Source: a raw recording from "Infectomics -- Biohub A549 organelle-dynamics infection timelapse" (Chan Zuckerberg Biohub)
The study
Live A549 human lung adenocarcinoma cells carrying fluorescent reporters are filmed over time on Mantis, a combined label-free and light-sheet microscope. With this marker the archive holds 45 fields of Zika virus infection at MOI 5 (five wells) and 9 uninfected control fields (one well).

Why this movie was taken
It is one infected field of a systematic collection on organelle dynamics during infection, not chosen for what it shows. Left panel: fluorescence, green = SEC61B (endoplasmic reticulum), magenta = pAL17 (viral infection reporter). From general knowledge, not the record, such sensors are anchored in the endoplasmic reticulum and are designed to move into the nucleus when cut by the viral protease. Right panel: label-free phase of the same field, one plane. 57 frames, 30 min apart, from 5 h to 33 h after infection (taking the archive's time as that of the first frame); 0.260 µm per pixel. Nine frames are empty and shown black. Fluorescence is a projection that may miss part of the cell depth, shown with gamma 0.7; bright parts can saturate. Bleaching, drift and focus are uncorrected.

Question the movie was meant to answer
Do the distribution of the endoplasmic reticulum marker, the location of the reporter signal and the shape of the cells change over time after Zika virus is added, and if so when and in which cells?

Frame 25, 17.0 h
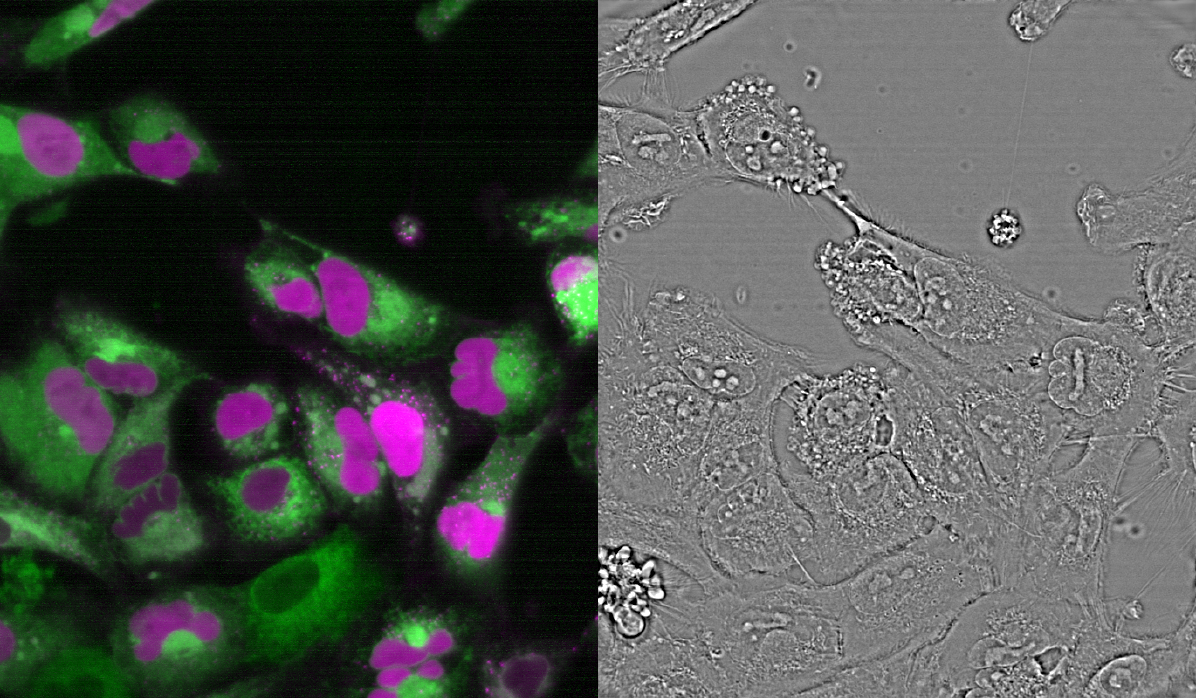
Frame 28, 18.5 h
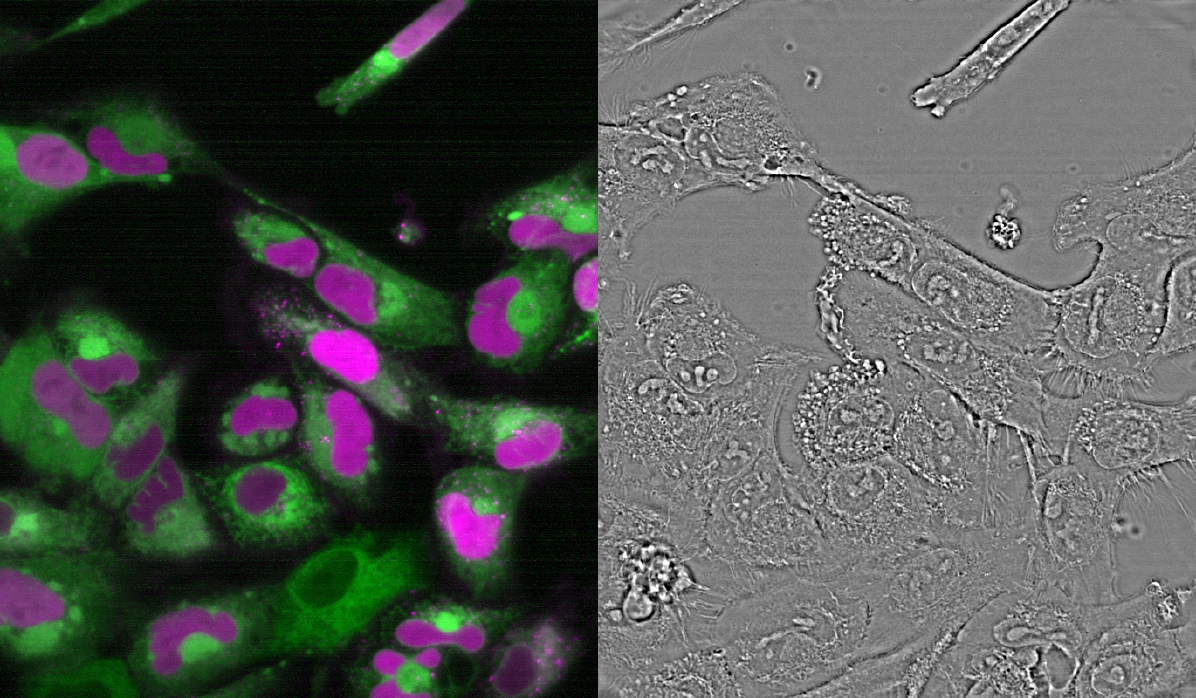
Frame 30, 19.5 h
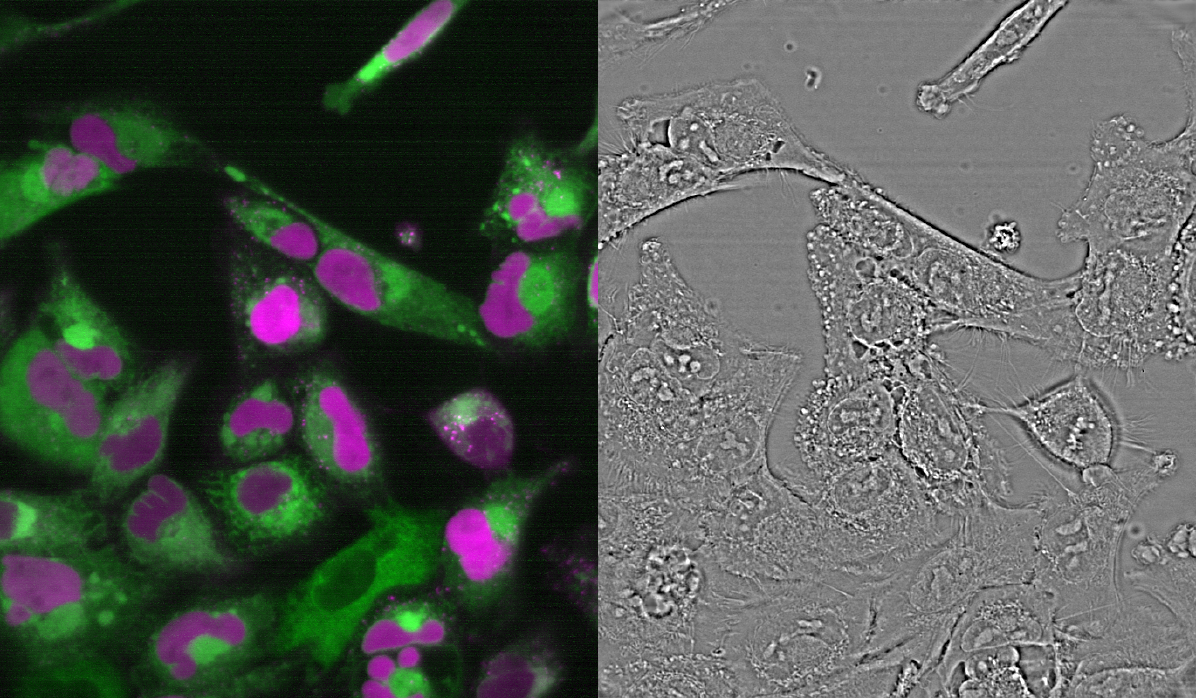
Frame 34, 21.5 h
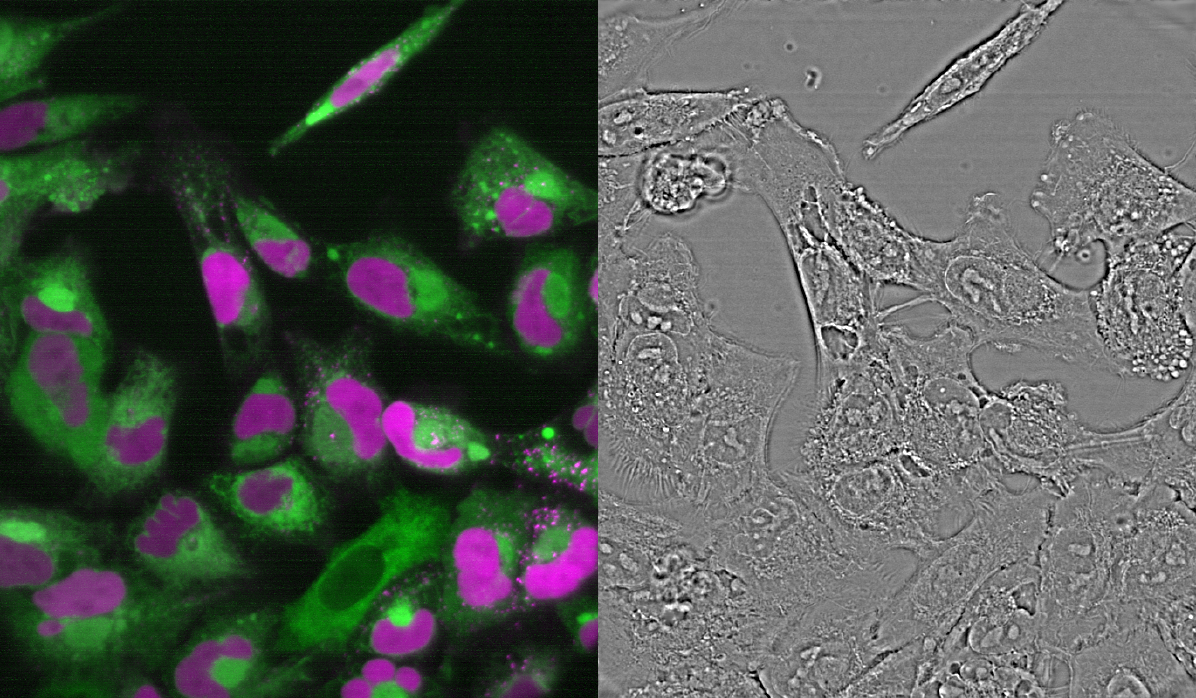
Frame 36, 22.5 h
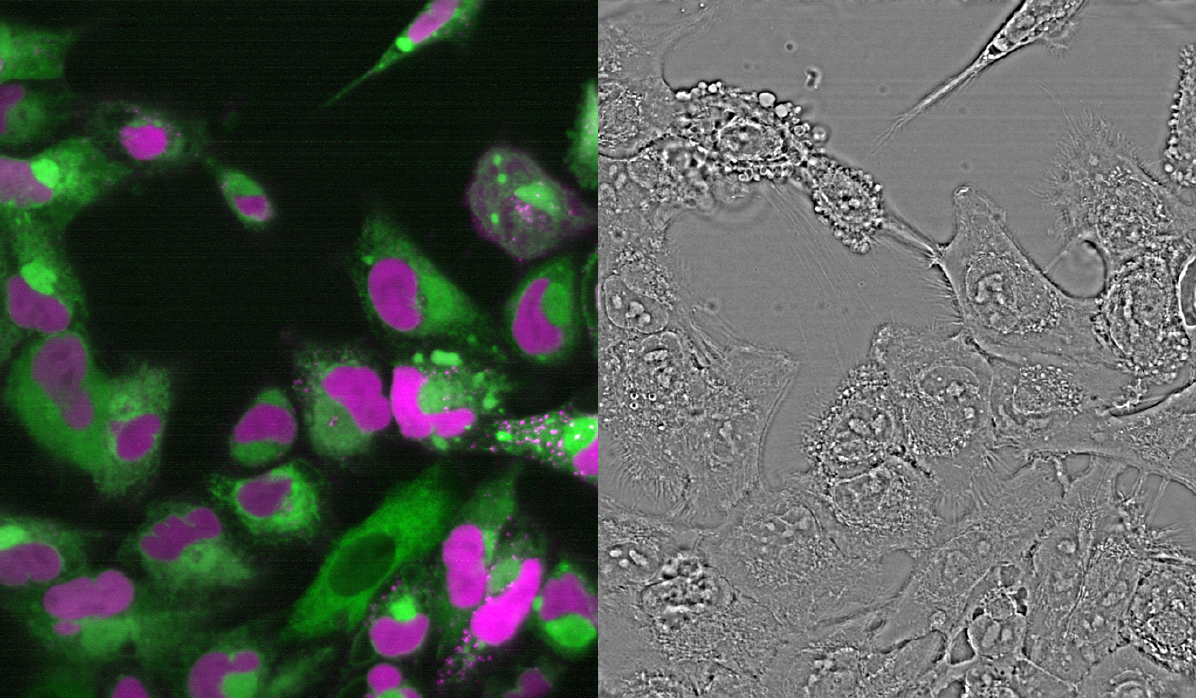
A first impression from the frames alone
An off-centre ER patch persists into metaphase and a daughter has a crescent nucleus around gathered ER within about an hour. Seen: SEC61B stays brightest on one side as the cell rounds at 19.5 h with a bar-like chromosome plate in phase. By 21.0 h one daughter's nucleus, now near saturation and apparently brighter than the mother's at 18.5 h, is already bent around gathered SEC61B with a pAL17 spot inside. Established: mitotic ER is normally pushed to the periphery and shared out. Inference: a mass may be inherited, possibly unequally, or rebuilt at the centrosome during exit, so that the nucleus re-forms around it instead of being slowly dented.

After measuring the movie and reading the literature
Clumped ER persists in two dividing infected cells
In two dividing cells of one Zika-infected field, a compact clump of endoplasmic reticulum was still visible while the chromosomes were being lined up, and in one of them a daughter had a crescent-shaped nucleus around gathered reticulum 1.5 hours later; whether the virus or the clump shapes the nucleus was not tested, and folded nuclei after division also occur without virus.

Not tested: viral identity of the clump, the centrosome's role, 3D partition between sisters, and control cells that start mitosis with an equally dense ER mass. Cause and mechanism are therefore inference.

Cells normally redistribute their endoplasmic reticulum (ER) at division, while Zika gathers ER beside the nucleus. The first reader's description holds. The cell rounds between 18.5 and 19.5 h; the nuclear reporter spills out at 19.0 h and phase shows a chromosome plate at 19.5 h, with SEC61B still in one off-centre patch. It peaks at 4.8 times the cell median over 59 µm²; 11 mitotic or rounded control cells in two movies gave 1.30-2.35. At 20.0 h the patch lies in the left of two bridged daughters. That nucleus is notched at 20.5 h and a crescent at 21.0 h; the mother's had been convex.

The count is small: a clear clump in 2 of 14 infected mitoses measured, both in this field, and 0 of 11 controls. Most infected mitoses had no obvious mass beforehand; of 4 reporter-positive cells judged to have gathered ER, 2 kept a clump, 1 dispersed it and 1 is suggestive. The second cell's clump shrank from 60 to 22 µm² over about an hour, and its daughters were convex at first and notched later. A deep crescent by 1.5 h was thus seen in 1 of 3 daughters followed.

Evidence against: in well B3 a looser patch dispersed at metaphase, daughters were convex, and dents with gathered ER came about three hours later, the stated refuting pattern in another cell. In B4 a reporter-negative mitotic cell had a 52 µm² bright perinuclear band, so size alone is not diagnostic. Uninfected daughters also had lobed or kidney-shaped nuclei; most control nuclear masks failed, so their frequency is uncounted.

Unequal inheritance is not established. The left focal sister holds 77-85% of measured SEC61B, but also more diffuse reporter, leaving 1.25-1.6-fold after normalisation. Signal more than halves on rounding: the projection misses depth and could distort these ratios. It is unlikely to create the clump, since controls were processed alike. Frames 30 min apart could hide brief dispersal.

Best reading: a dense, probably viral ER mass persisted into mitosis in two cells; in one, a daughter's nucleus formed bent beside gathered ER. The record reports none of this. The nearest opened paper describes the compact Zika viroplasm and normal spindles in infected cells; following the ER mass through division is what remains new, in passages read. A decisive test is 3D imaging of both sisters with dsRNA or NS4B and a centrosome marker, with matched control divisions.

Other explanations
1) Ordinary post-mitotic nuclear folding beside the centrosomal zone. For: uninfected daughters with lobed or kidney nuclei within 1-2 h, by eye (fov6 f36-49; fov1 f23-25); one usable control mask 0.89, 1.8 µm. Against: focal concavity about 5 µm, but n=1 against n=1 measured. About 50% for the nuclear shape; it does not explain the metaphase clump. 2) ER dispersed, then rebuilt at the centrosome. For: B3, patch 2.89/62 µm² at f42, 2.08/2.9 µm² at f43; daughters convex (0.93-0.96 at f45-46), gathered ER and dents at f50-56, about 3 h or more later. Against in the focal cell: a patch in every frame f28-f32, at 30-min spacing. About 30%. 3) Bright perinuclear ER of ordinary mitosis. For: B4 f10, a reporter-negative cell, has index 2.72 and a 52 µm² curved band around the chromosome area (771 px), so region size alone does not separate the two cells; form and peak do. About 15%. 4) Projection stacking in a rounded cell. Against: equally processed rounded controls are low. About 5-10% for the clump; it does undermine the partition ratios. 5) SEC61B overexpression aggregate. Against: none in 11 controls. About 10%.

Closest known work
Nearest opened: PMC8699624 (passages): Zika condenses ER into a compact, toroidal viroplasm; the few infected cells seen in mitosis appear to have normal bipolar spindles and cytokinesis (Figure S1a by its text, not viewed; it might show the ER). What is left as new: following the gathered ER through division, in 2 cells. PMC13517270 (opened, passages): compartment with centrosome in its core, NS3 alone makes a similar structure; no mitosis in passages read. PMC10754076 (opened, passages): live Zika ER clusters grow, merge and converge by the nucleus and rarely split; no host division in passages read. PMC9640912 (opened, passages): ER marker with protease-released nuclear reporter in dengue; no division. PMC1750924 (abstract only): aggresomes pass through mitosis to one daughter; same logic, neither viral nor ER. PMC5180086 and PMC9093132, abstracts only: Zika mitotic abnormalities in neural progenitors, other readouts.

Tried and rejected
Segmentation of dark control nuclei failed in most masks, so no infected/control statistic on crescents is claimed. Whole-cell masks in crowded fields included neighbours; tight discs were used for controls and the key infected cells, other infected cells have only the looser mask. Mitoses were picked by eye, not exhaustively; A3 f5 and others were not measured. Absolute ER inheritance rejected because total signal falls on rounding. Second cell's partition was not measured: a bright neighbour touches its right daughter at f37-40. B4 f16 index 6.75 rejected because the mask includes a neighbour; by eye most spots and ER go to the lower daughter, whose nucleus is bent by f20-24, but at f18-19 masks give 0.96 and 0.91. Centroid polarity was uninformative (0.02-0.25). Two searches on compartment inheritance found nothing; papers were passage-searched only.

